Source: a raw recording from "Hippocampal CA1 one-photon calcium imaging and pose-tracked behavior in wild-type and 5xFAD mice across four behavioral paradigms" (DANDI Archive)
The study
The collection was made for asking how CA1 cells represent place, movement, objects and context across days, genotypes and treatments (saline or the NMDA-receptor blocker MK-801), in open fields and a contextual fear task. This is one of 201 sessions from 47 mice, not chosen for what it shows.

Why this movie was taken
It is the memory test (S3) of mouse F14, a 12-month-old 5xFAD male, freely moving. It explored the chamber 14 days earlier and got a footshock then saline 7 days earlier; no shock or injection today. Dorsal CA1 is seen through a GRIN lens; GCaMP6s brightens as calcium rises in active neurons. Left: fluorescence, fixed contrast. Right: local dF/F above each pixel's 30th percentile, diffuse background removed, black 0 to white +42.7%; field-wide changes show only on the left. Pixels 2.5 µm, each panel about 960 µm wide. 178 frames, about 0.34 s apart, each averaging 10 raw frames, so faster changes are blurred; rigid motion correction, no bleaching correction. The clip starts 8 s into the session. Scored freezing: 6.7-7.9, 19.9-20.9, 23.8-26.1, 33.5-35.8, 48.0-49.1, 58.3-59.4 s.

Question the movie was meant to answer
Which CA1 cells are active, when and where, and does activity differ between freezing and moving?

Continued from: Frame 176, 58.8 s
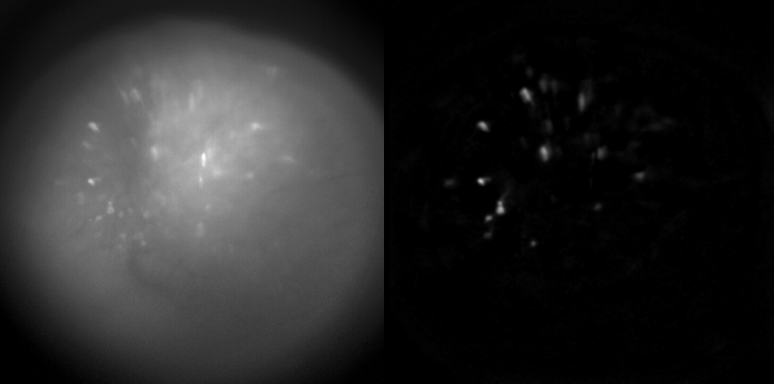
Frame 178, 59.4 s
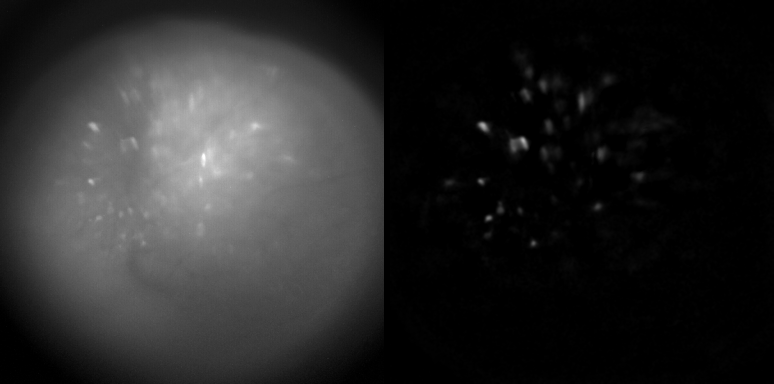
CA1 brings back a pair of neighbouring sources during the sixth freezing bout. Just left of the left-of-centre cell, two touching lobes go from almost nothing at 58.8 s to clear at 59.1 s and bright at 59.4 s. GCaMP6s lags firing by only a few hundred milliseconds, so most of this spiking probably came after freezing began at 58.3 s. The same lobes, with the same shape, fired at 54.4 and 55.7-56.1 s while the mouse was not scored as freezing, so they are not freezing-specific. They rise and fall together each time, which fits one cell with a thick, calcium-filled dendrite, or two cells with shared input.

Meanwhile the left-of-centre cell fades, leaving two weak sources, and the top of the lower-left chain dims as its inward fan disappears. These earlier rises look like brief bursts now decaying. The upper left-flank neuron dips and then recovers, perhaps through renewed firing or a small focus change. As in the third and fifth bouts, cells begin firing inside immobility, so freezing again brings turnover rather than silence.

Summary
CA1 in this mouse works as a rotating set of active neurons. Synaptic input probably drives spike bursts, calcium enters, and GCaMP6s brightens, then fades over seconds as calcium is cleared. Dozens of cells are lit at 0.0 s, and activity thins before the first freezing bout at 6.7 s; the central glow falls about 12% in that time and then roughly levels, so early bleaching may contribute. The left flank fires together at 9.1-9.4 s and partly again at 10.4 s. Quiet spells come at 12.8-13.4 s and near 16.8 s with no freezing scored. Activity is broader around 14.8, 32.2, 43.3, 52.0-52.4 and 56.1 s, usually with a brighter central glow, so somata and neuropil may share excitation. Some groups recur: a left-flank soma and a left-edge cell about 150 µm away start in the same step at 17.1 and 28.5 s, and the same band-like processes light at 18.5 and 32.2 s. Touching neighbours also take turns (29.5-32.2 and 42.3-45.3 s). Opposite changes in close neighbours show real turnover, although focus shifts probably add to some field-wide changes.

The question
The movie answers this partly. It shows clearly which sources are active and when, but "where" only within the tissue, because the mouse's position is not shown. Activity is lower on average in freezing: leaving out the first 6 s, about 4.8 of 89 sources exceed 10% dF/F during freezing against 7.7 outside it, a gap that shifting the bouts in time matches in about 4% of cases. Another 5xFAD mouse's memory test gives a similar difference (3.1 against 5.7 of 44 sources). Activity also follows body motion weakly. But the drop is not consistent: the fifth bout starts with almost none, activity rises before the second bout (19.5 s), and it also falls without freezing (12.8-13.4, 16.8, 35.9-40 s). Freezing never silences CA1: a left-edge cell peaks at 7.1 s, a right-of-centre cell starts at 24.8 s, the upper flank neuron at 48.3 s and a two-lobed pair at 59.1 s. All of these also fire outside freezing; the pair, for example, is active at 54.4 and 55.7-56.1 s. Six short bouts and slow calcium decay cannot establish a freezing-specific group.

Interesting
1. A central soma-like source stays bright in raw fluorescence (10.7-59.4 s) but changes little in dF/F. It could have high resting calcium, as reported in neurons beside plaques in amyloid mice (PMC9527523), strong GCaMP expression, or autofluorescence. The persistence is clear, the cause unknown. Ratiometric or lifetime calcium imaging with a plaque dye, in both genotypes, would help separate these.

2. Close neighbours alternate, as in the left-flank pairs (26.9, 29.5-32.2 s) and the upper cells (42.3-45.3 s). Separate place tuning could be enough, since neighbouring CA1 place cells have firing fields no more alike than distant ones (PMC12933062); local inhibition is another possibility. I am fairly sure they fire separately, but not that they avoid each other. Demixed traces from whole sessions, compared with shuffled data and tracked position, would test it.

3. Strong bursts light neurite-like processes (0.7, 18.5, 45.0, 52.7 s). The left-edge fan rises and peaks with its soma at 7.1 s, but falls about four times relative to it by 7.7 s, as thin dendrites clearing calcium quickly would. This could be back-propagating spikes or dendritic calcium events. Neurites are likely in the curved examples, while a dendritic origin is a guess. Faster two-photon imaging of sparsely labelled cells would show the order.

